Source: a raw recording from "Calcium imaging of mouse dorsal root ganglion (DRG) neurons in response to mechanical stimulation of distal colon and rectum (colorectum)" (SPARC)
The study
The authors remove mouse colorectum with its spinal nerves and dorsal root ganglia (DRGs, T12 to S1), keep them alive in warm Krebs solution, and image sensory neurons during mechanical and chemical stimulation of the colorectum, to locate colorectal afferents among the ganglia.

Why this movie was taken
It is one of many recordings, across ganglia and stimuli, and was not chosen for its content. It shows the L5 DRG of a male mouse (26.4 weeks, zymosan group; treatment not described). VGLUT2 neurons express the calcium sensor GCaMP6f (brighter when calcium rises). The stimulus, inferred from the file name, is probably graded colorectal distension (15 to 60 mmHg); onset times are not recorded. Widefield; 175 frames over about 35 s (timing from this mouse's other recordings), one kept in 12, so brief events can be missed. Scale unknown. Top: fluorescence, reduced in size. Bottom: same field, aligned, each spot's rise over baseline relative to its surroundings (black none, white 4%), lightly smoothed; it hides whole-field changes, and movement, focus shifts or debris can light it up. Few DRG neurons serve the colon.

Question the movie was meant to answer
Do any neurons in this ganglion change calcium during the recording, and if so, where and when?

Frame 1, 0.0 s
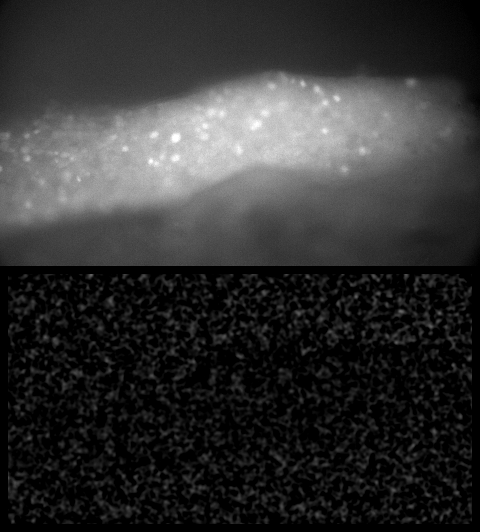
The L5 dorsal root ganglion houses the cell bodies of sensory neurons, each sending one axon branch to peripheral tissue and another to the spinal cord. When a distended gut wall stretches a colorectal ending, mechanically gated channels depolarise it and spikes travel up the axon. If they invade the soma, voltage-gated calcium channels open, and GCaMP6f should brighten within a fraction of a second and fade more slowly as calcium is cleared. The probable stimulus, graded distension, therefore asks which somata here belong to colorectal afferents. In mice, colorectal afferents concentrate in thoracolumbar and lumbosacral ganglia, with L5 mostly serving the hindlimb, so few or no responders would be unsurprising.

At the start, the ganglion shows no localised calcium rise: the baseline-relative map carries only fine speckle, no stronger over the ganglion than over the surrounding bath. The scattered bright somata in the raw view are therefore not evidence of firing. They probably differ from their dim neighbours in sensor expression, depth or resting calcium, and a few could be calcium-loaded, injured cells. The diffuse glow between them is probably out-of-focus neurons and axons plus tissue autofluorescence, which would dilute any small response from a deep cell.

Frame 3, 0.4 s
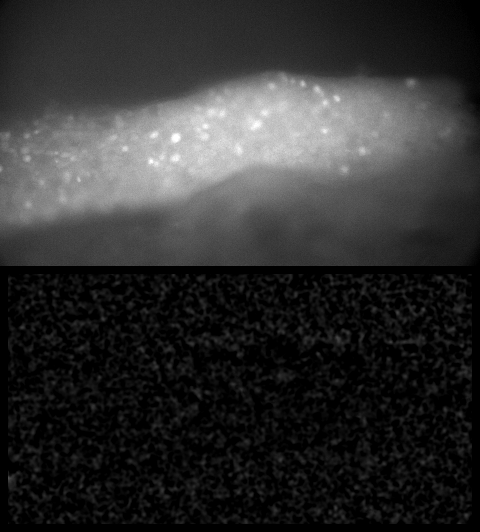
The L5 neurons stay quiet over this first 0.4 s: no soma brightens in the raw view, and no cell-sized spot rises above the speckle in the baseline-relative map. GCaMP6f reaches its peak within about 0.1 to 0.2 s of a spike in other neurons, so a burst starting early in this interval in a well-focused soma should already show. The silence says little about colonic input, because distension may not have begun. Isolated spikes could also go unseen, either because they admit too little calcium to lift a soma above the background glow or because they pass the axon's T-junction toward the spinal cord without strongly invading the soma.

The only structured signal, a faint streak along the ganglion's margin, follows the tissue edge rather than any cell, so it is probably a slight shift of the ganglion, not calcium entry.

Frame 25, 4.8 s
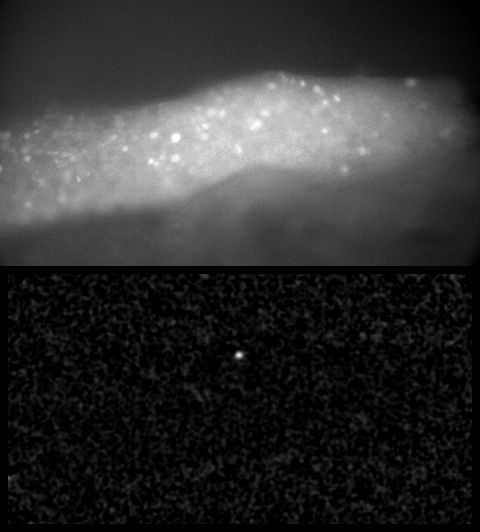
One neuron near the ganglion's margin now begins a sustained calcium rise while its neighbours stay quiet. Its fluorescence first slips by about 1% until roughly 1.4 s, probably the tail of earlier calcium entry. It then climbs from about 2.2 s, stands out as a compact, soma-sized spot by 2.4 s, and is 4 to 5% above its starting level by 4.8 s, without moving. After single spikes, GCaMP6f in such ganglia returns to baseline within 1 to 2 s [PMC6513768]. This climb therefore suggests that calcium enters faster than pumps and mitochondria clear it, probably through repeated spikes invading the soma.

The cell does not stand out in the raw view, which supports the earlier point that resting brightness does not identify active neurons.

Distension is an unlikely trigger. In a distension recording of this mouse's L6 ganglion, several somata fire in four bouts of about 5 s, beginning near 7, 13.5, 20 and 26 s, much like the published series of 5 s pressure steps [PMC6513768]. If the timing was the same here, this rise precedes the first step by more than 4 s, so ongoing discharge fits better. Tissue movement is unlikely, because other somata and the nearby edge show no matching change, but a slow injury-related calcium leak remains possible.

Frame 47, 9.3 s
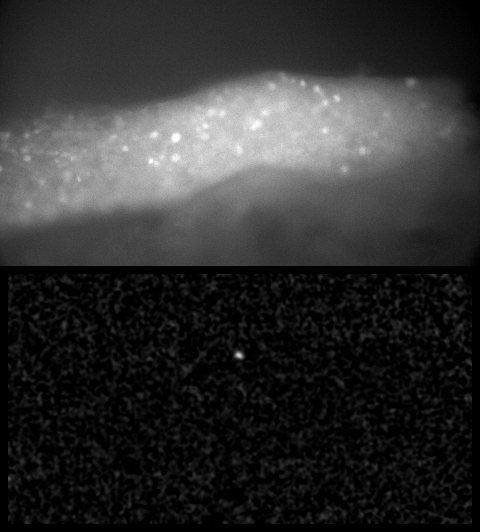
The same neuron reaches its calcium peak near 5 to 6 s, about 5% above its level just before the rise, then eases to a little over 4% by 8 to 9 s; no other cell convincingly joins it. Its spot stays in place and below the map's ceiling, so the peak is real rather than clipped. Calcium entry must still nearly balance removal by pumps and mitochondria, probably because spikes keep invading the soma, with firing perhaps slowing slightly.

The neuron does not brighten near 7 s, when the first pressure step probably begins, judging by the L6 responses in this mouse. That weakens tonic firing in a distension afferent as the explanation, while ongoing discharge or a leak still fits.

A fainter patch farther along the same margin is probably not a second neuron, although a dim soma lies there. From 5.6 s it changes shape and strength, gains a dark flank by 7.8 s and has nearly gone by 9.3 s. It flickers together with a faint band just outside the ganglion, where no neurons lie, as a moving strand or drifting debris would. The neuron's spot does not follow it.

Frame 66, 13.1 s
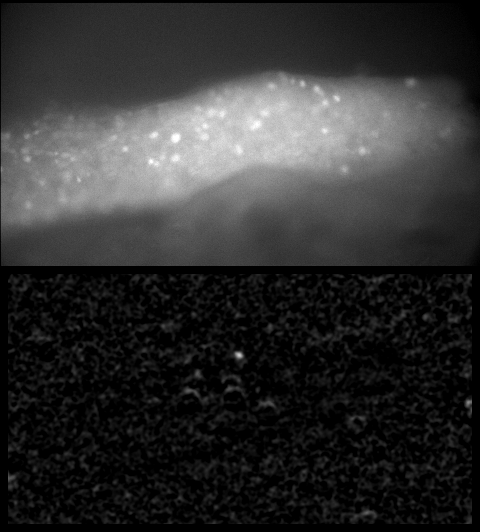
The marginal neuron still holds its calcium high, more than 10 s after its rise became visible, and no other cell joins it. Its spot stays compact and fixed while easing only slightly, from about 4.3% to 3.9% above its earlier level. GCaMP6f itself would decay much sooner, so calcium is probably still entering, or clearance is impaired. A rapidly adapting afferent now fits poorly. Graded pressure should produce stepwise rises in a distension afferent, but none shows, although the signal lies well below the map's ceiling. Ongoing discharge and a leak remain the better fits.

The arcs that appear together at 13.1 s are probably not new responders. They are thin crescents, mostly bowed the same way, whereas calcium entry should fill a soma. They coincide with a shift of the aligned field, so fixed shadows, probably dust on the optics, are likelier. Two other distension recordings from this mouse shift at nearly the same time, so the colorectum may be pulling on the ganglion as a pressure step begins. The neuron's spot barely changes through this shift, which further separates its signal from sideways movement.

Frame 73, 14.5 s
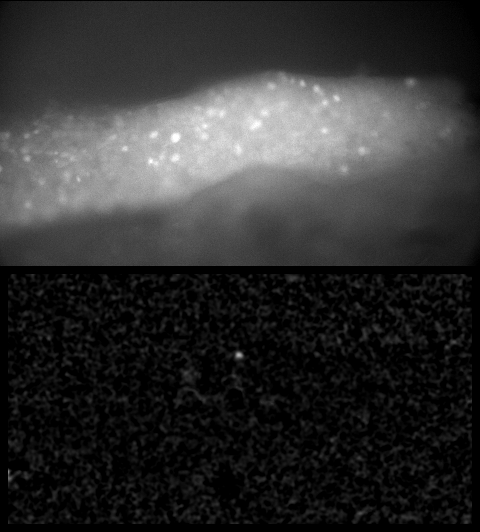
The marginal neuron keeps its calcium high through another 1.4 s, close to 4% above its level before the rise; its spot looks slightly weaker by the end, but not beyond its earlier flicker. Entry therefore probably still nearly offsets clearance. It neither rises nor falls as the tissue shifts, although a pressure step probably began near 13 s, so this cell does not behave like a distension afferent.

A broader patch farther along the margin brightens from 13.5 s, peaks near 13.9 s and is almost gone by 14.5 s. It lies where a patch flickered earlier and appears beside a darkened area and a second bright area outside the ganglion, where no neurons lie. A fast rise and slower fade could suit GCaMP6f after a brief burst, but calcium in one soma would not change the bath beside it. A strand or debris moving across the margin is therefore likelier.

The thin arcs fade as the field shifts back, supporting the view that they reflect displacement rather than calcium entry.

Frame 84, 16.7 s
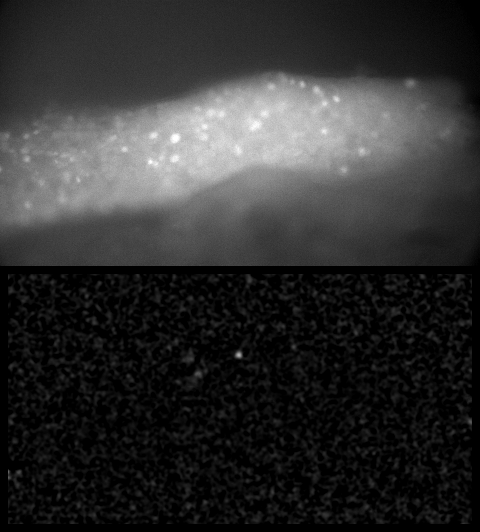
The marginal neuron keeps its calcium raised, now about 14 s after the rise first showed, although it has eased to roughly 3.7% from its 5% peak. Its spot stays compact and fixed, and the slight weakening at 14.5 s does not continue, so that was probably flicker. Calcium entry is still nearly matching removal by pumps and mitochondria, but a slow sag like this cannot tell sustained firing from a leak. It shows no added rise during what is probably the second pressure step, which again argues against distension as its drive.

Two faint patches farther along the margin are absent at 15.3 s, appear together by 15.7 s, nearly vanish at 16.3 s and partly return at 16.7 s. The lower lies near a small, dim soma, but its partner lies at and beyond the ganglion's edge and waxes and wanes with it. Brief bursts would not light both, so a moving strand or passing debris is likelier. The marginal neuron does not follow these fluctuations, which again suggests that its signal has a separate cause.

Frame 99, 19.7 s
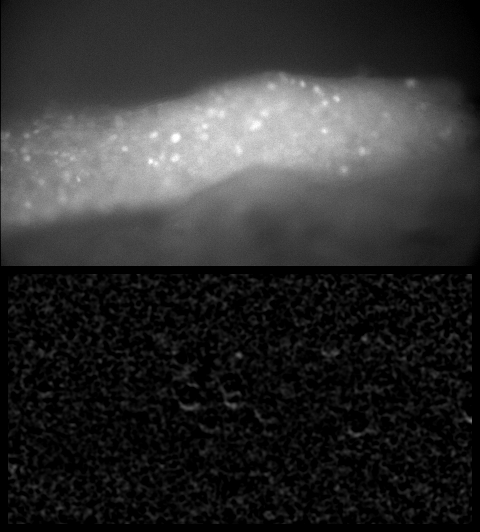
The marginal neuron's calcium is now falling more quickly: its spot stays compact and fixed but weakens from 16.7 s, from about 3.7% to 2.7% by 18 to 19 s and about 2% by 19.7 s, the faintest since the rise was established. This decline over about 3 s is slower than GCaMP6f's own decay after a single spike, so firing probably tapers while pumps and mitochondria gradually clear the calcium load. A constant leak with steady clearance fits less well. Falling distension fits poorly too: the decline runs on as the tissue shifts at 19.3 s, when the third pressure step probably begins and a distension afferent should be recruited. Waning ongoing discharge is likelier. Focus drift could contribute, but the dimming began before that movement.

A compact spot farther along the same margin is present at 17.7 s, gone by 18.1 s and faintly back at 19.7 s. It could be a brief burst, but it lies on a blurred bump at the tissue edge, so movement or debris is at least as likely.

The arcs returning with another shift of the field are probably fixed shadows, as before, not recruited neurons.

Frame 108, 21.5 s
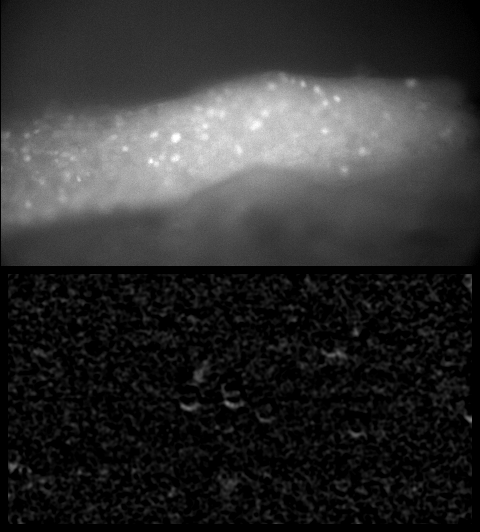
The marginal neuron's calcium has now sunk back close to its level before the rise: its spot is faint but still in place at 20.1 to 20.9 s and lost in the speckle by about 21.3 s, ending a rise of some 19 s. The decline that began after 16.7 s therefore looks like a real recovery. Spikes have probably stopped or slowed enough for pumps and mitochondria to clear the soma. The tissue is still displaced, but the spot survived the similar shift at 13.1 s; a focus change remains possible.

Recovery argues against a steady leak. It also comes while the third pressure step is probably being held, when L6 distension afferents in this mouse fire strongly, so the end of a spontaneous bout fits better than the end of distension.

A streaky patch just inside the same margin appears at 20.3 s, vanishes by 20.9 s and returns from 21.3 s, at the site of the earlier flickering. Its smeared shape favours a moving strand. The spot on the tissue-edge bump changes position and shape, so it is probably debris or edge motion, not a soma.

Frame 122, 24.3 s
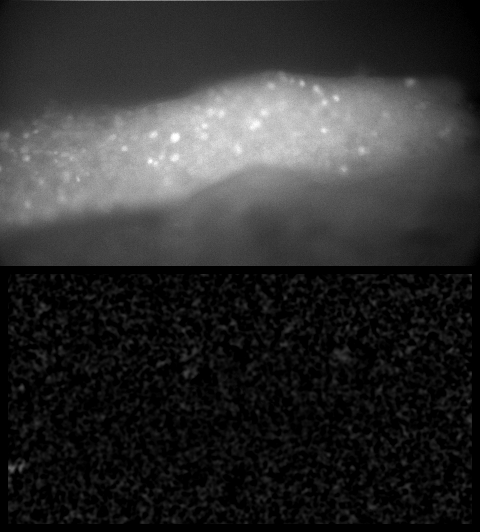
The marginal neuron's calcium keeps falling, to about 1% below the level from which it rose. The map, which shows only rises over baseline, leaves the cell black, but the soma continues to dim while its neighbours do not. The neuron was therefore probably already loaded with some calcium when the recording began, by spikes that have now stopped or become sparse, and pumps and mitochondria are bringing it nearer its true resting level. The tissue has come back close to its original position by 24.3 s, so sideways displacement does not explain the loss, although a focus change confined to this cell could.

This quiet spans most of what is probably the third pressure step, so the neuron is not following distension.

No second neuron responds securely. The arcs persist to 23.9 s and vanish together at 24.3 s, faster than calcium would clear from several cells at once; several do not overlie bright somata, which favours fixed shadows. An elongated streak near the marginal somata strengthens to 23.9 s, then collapses with them, so it too is probably mostly displacement. The faint residue there barely exceeds the speckle.

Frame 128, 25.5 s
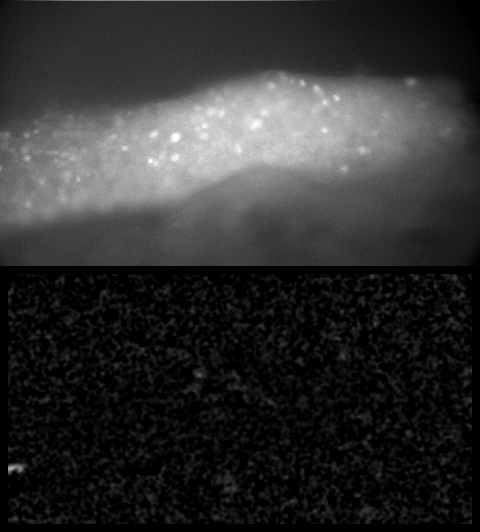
The marginal neuron stays at its new low, more than 1.5% below its starting level, with the tissue settled. Its firing has probably stopped or become sparse.

Elsewhere, a brief burst in the marginal cluster is possible but not secure. The faint residue left there at 24.3 s becomes a small patch at 24.7 to 24.9 s, weakens from 25.1 s and is nearly gone by 25.5 s. A few spikes admitting calcium, then clearance within a second, would produce this time course. The map is almost flat elsewhere at 24.9 s, so a shift of the whole ganglion explains it poorly. But the patch is broader than the marginal neuron's spot, is centred in a gap beside the bright somata and begins as a smear. An out-of-focus soma is possible, as is local movement or debris.

The streaky patch just inside the margin peaks at 24.5 s, vanishes by 24.9 s and returns with fine diagonal streaks, which favours a moving strand. The faint patch appearing beyond the ganglion is not a DRG neuron. No sustained calcium rise like the earlier plateau has developed.

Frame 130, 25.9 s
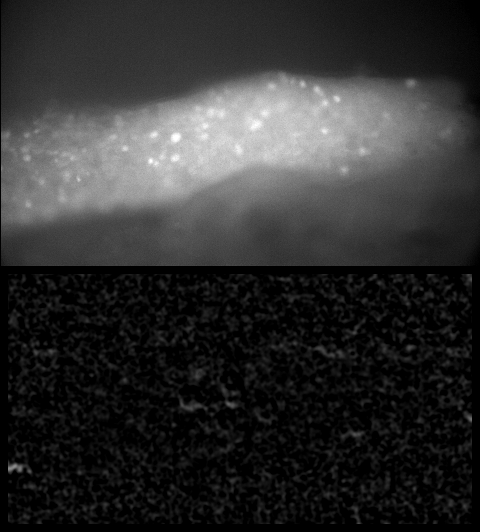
No neuron shows a secure new calcium rise, and the marginal neuron stays low, with no plateau returning. Brightening just inside the margin is faint at 25.5 s, compact at 25.7 s, and weaker and blurred by 25.9 s. It lies close to a dim soma, and a few spikes could lift GCaMP6f this fast, but a fall within 0.2 s is quick for calcium clearance. The same site has flickered since about 6 s, in step with a band just outside the ganglion where no neurons lie. Two other recordings of this ganglion show the same pairing, one of them with mucosal shear instead of distension. A strand or debris moving over the margin is therefore likelier than firing.

The arcs at 25.9 s come back together as the field shifts, so they are again probably displacement. The shift probably marks the fourth pressure step, because L6 somata in this mouse start a bout near 26 s; no L5 soma brightens with it yet. The ragged patch cut off by the field border persists, but it is drawn out along one line rather than filling a rounded cell.

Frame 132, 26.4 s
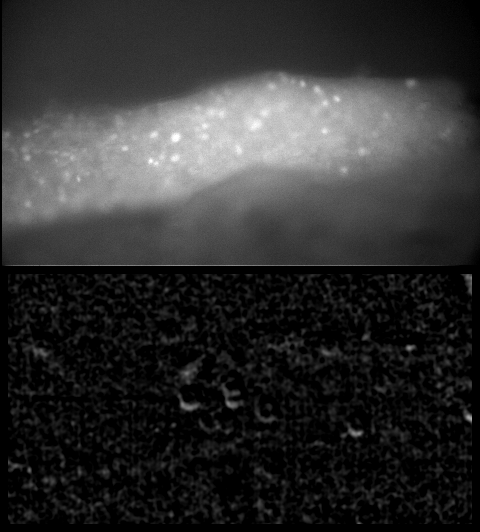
The ganglion shows no secure new calcium rise over this half second, although the highest pressure step has probably just begun, and the marginal neuron stays low. A small soma at the ganglion's edge, visible in the raw view, gains a compact spot that is barely present at 25.9 s and stronger at 26.1 and 26.4 s. A few spikes invading the soma could lift GCaMP6f this quickly, but the soma brightens only on the flank facing the ganglion while its outer flank dims. A bright cell shifting at a tissue edge leaves just that paired signal, and the spot grows as the field moves, so displacement is likelier.

The arcs sharpen together during this shift, again favouring displacement. The patch just inside the margin spreads from a faint blur into a straight-sided wedge by 26.1 s, then holds. Calcium should fill a rounded soma, so a moving strand is likelier. The ragged patch at the field border fades, consistent with a border effect of the moving tissue.

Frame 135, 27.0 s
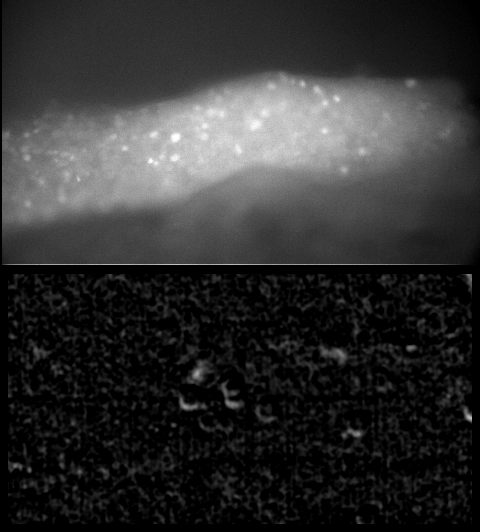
No neuron responds securely over this interval, and the marginal neuron remains at its low level, although the highest pressure step is probably being held. The wedge just inside the margin almost disappears by 26.6 s, returns faintly at 26.8 s and becomes a brighter, more compact patch by 27.0 s, close to a dim soma. Spikes invading that soma could raise calcium this fast, and the nearby arcs barely change, so a shift of the whole ganglion explains the patch poorly. But its changing shape and centre, and its pairing with brightening just outside the ganglion, still favour a locally moving strand or drifting debris.

The streak beside the marginal somata strengthens more gradually, but remains elongated rather than filling one cell, so a return of calcium in that cluster is unproven. The edge soma's spot weakens by 27.0 s although the arcs persist; clearance after a brief burst is possible, but a small local shift of that cell against the tissue edge is likelier.

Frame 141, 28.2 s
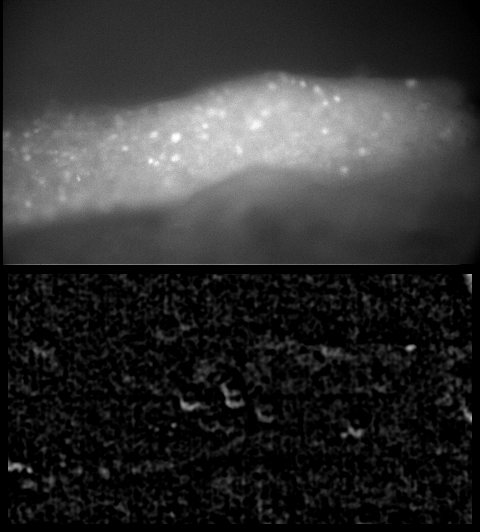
The ganglion shows no secure new response over this interval, and the marginal neuron stays at its lowest level, about 2% below where it started. Its discharge has probably lapsed, even though the highest pressure step is probably being held.

The patch just inside the margin stays bright to 27.2 s, dims at 27.4 s, partly recovers by 27.8 s and is almost gone by 28.2 s. Repeated brief spike bursts, followed by clearance of calcium, could produce this. Because the nearby arcs hold nearly constant, a shift of the whole ganglion explains it poorly, but the patch stays smeared, changes shape and flickers with the band outside the ganglion, so a moving strand remains the better reading.

The streak beside the marginal somata fades gradually without ever filling a cell, so firing there remains unproven. The soma at the ganglion's edge brightens again to 28.2 s, but its spot is small and flattened, only one flank brightens, and the tissue remains displaced, so an edge shift is likelier than spikes.

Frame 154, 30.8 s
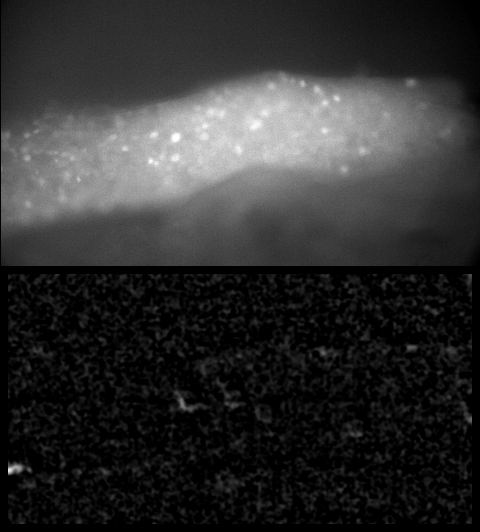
The marginal neuron begins a second calcium rise. After staying at its lowest level until about 29 s, its soma brightens steeply from 29.6 s, gaining about 3% by 30.2 s and holding it to 30.8 s. The brightening forms the same compact spot as the first rise. The map shows it only faintly, because the cell starts from below its baseline. Renewed spiking has probably reopened voltage-gated calcium channels in the soma. Movement explains it poorly: the tissue is held still from 28 s until after 30.4 s, and neighbouring somata do not brighten.

The rise starts more than 3 s into what is probably the highest pressure step. Late recruitment of a high-threshold afferent is possible, but the first rise came before any step, so intermittent ongoing discharge fits both better.

The patch just inside the margin is lost at 28.6 s, clear at 29.0 s, gone at 29.4 s and back at 30.0 s, smeared and differently shaped each time, as a moving strand would be. By 30.8 s the tissue has shifted back, and most arcs fade together within 0.4 s with the edge soma's spot, which favours displacement. The streak in the marginal cluster dims with them.

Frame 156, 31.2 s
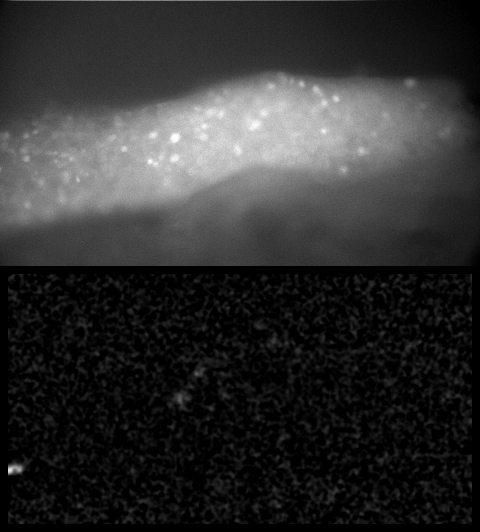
The marginal neuron's second calcium rise passes its peak as the tissue settles: the soma has lost about 1% since 30.8 s but is still well above its earlier low. Spiking has probably slowed, letting clearance by pumps and mitochondria overtake entry.

No other neuron shows a secure rise. The edge soma's spot and the signal in the marginal cluster sink into the speckle by 31.0 s, along with most remaining arcs. Separate neurons would rarely clear calcium so synchronously, which again favours displacement over firing.

The arc beside the brightest soma outlasts the others, then softens into a faint, rounder patch at 31.2 s. Weak calcium entry is possible, but the patch hugs that soma's side, where a small residual shift would leave a false signal. Another faint patch appears near a small soma at 31.2 s, at the site of the earlier flickering, so it is probably the same moving strand.

A bright patch cut off by the field border barely changes while the arcs vanish. It lies inside the ganglion, so a partly visible active soma is possible, but it is drawn out and truncated, which leaves a border effect or debris at least as plausible.

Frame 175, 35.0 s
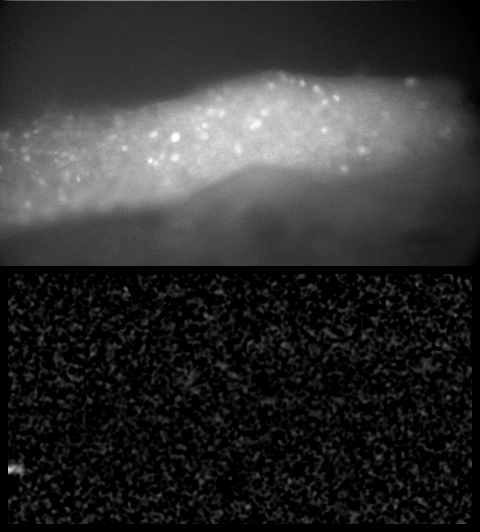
The marginal neuron's second calcium rise subsides: its soma still stands about 1.5% above its earlier low at 31.4 to 32.5 s, dims by about 33 s and is nearly back at that low by 34 to 35 s. The tissue is settled throughout and neighbouring somata hold steady, so this looks like clearance after renewed firing stopped or became sparse. The rise and fall of about 4 s resemble a short bout of discharge, much smaller than the first.

A patch near the small soma just inside the margin is absent at 32.4 s, bright at 33.0 s and gone by 33.8 s. It is a diagonal streak that brightens with a band outside the ganglion, so a moving strand is likelier than a burst. The border patch persists nearly unchanged and drawn out along one line, which favours a border effect or debris over active firing. The stronger speckle at 35.0 s covers bath and ganglion alike, so it is noise.

Overall, one neuron convincingly changed calcium: a long rise from about 2.2 to 21 s and a short one from about 29.6 to 33 s. Neither follows the probable pressure steps, so it is a poor candidate for a distension afferent.

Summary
Sensory neurons in the L5 ganglion carry spikes from peripheral tissue to the spinal cord. When spikes invade a soma, voltage-gated channels admit calcium and GCaMP6f brightens; pumps and mitochondria then clear it.

Nearly all visible neurons stayed quiet. One neuron near the margin began a calcium rise at about 2.2 s, peaked 5% above its earlier level at 5 to 6 s, eased slowly to 3.7% by 16.7 s, then fell faster and crossed its starting level by about 22 s. Calcium entry probably nearly balanced clearance for most of this time, most likely through repeated spiking. It sank a further 2% by 26 to 29 s, so it was probably already firing when the recording began. From about 29.6 s it rose again by about 3%, and was back near its low by 34 s.

The flicker just inside the margin is probably a moving strand or debris: it brightens together with a band outside the ganglion, here and in two other recordings of this ganglion. Arcs that appeared and vanished together were probably fixed shadows displaced by tissue shifts. They even bowed in opposite directions at 13.1 and 27.0 s, which calcium filling somata would not produce.

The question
Yes: one neuron convincingly changed calcium, twice. It lies just inside the margin, midway along the visible ganglion, and was active from about 2.2 to 21 s and from about 29.6 to 33 s. Its compact, fixed spot is absent at 1.8 s, strong at 13.1 s and gone at 24.3 s; the second rise is faint in the map because it starts from below the map's baseline.

A patch in the marginal cluster (24.7 to 24.9 s) and the border patch (to 35.0 s) are unresolved. The edge soma brightens on one flank only and follows the tissue shifts.

The neuron probably does not report distension. This recording's tissue shifts match those in two other distension recordings from this mouse, and L6 somata in one of them fire in four bouts of about 5 s, beginning near 7, 13.5, 20 and 26 s. Here the first rise preceded the first of these times by over 4 s, and calcium fell through the third. In earlier work from a similar preparation, only 7 of 791 colorectal afferents lay in L5, all high-threshold [PMC6513768]. The stimulus timing is inferred, not recorded, and brief or weak responders could still be missed.

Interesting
1. The neuron's two rises ignore the probable pressure steps, and what appears to be the same soma also brightened near 20 and 34 s in a mucosal shear recording. Ongoing discharge would explain both, perhaps from injury, inflammation or another tissue; a late response to the highest pressure could explain only the second rise. I am confident of both rises, less so of the cause. A recording without stimulation, logged pressure and retrograde tracing from the colorectum would test this.

2. The neuron fell below its starting level before rising again, so its opening brightness was not true rest. In mice with an inflamed paw, lidocaine on the nerve silenced spontaneous firing and revealed the true calcium baseline of L4 neurons [PMC11017743]. The same block here would show whether spikes arrive from the periphery or arise in the ganglion. Slow focus change in this one cell is less likely, because neighbouring somata held steady.

3. The brightest somata showed no secure response, while the responder was inconspicuous at rest. Sensor expression, depth or calcium-loaded, damaged cells could explain this. The mismatch is fairly certain, its cause is not. A final high-potassium challenge would test responsiveness, and ATF3 staining would test for injury.

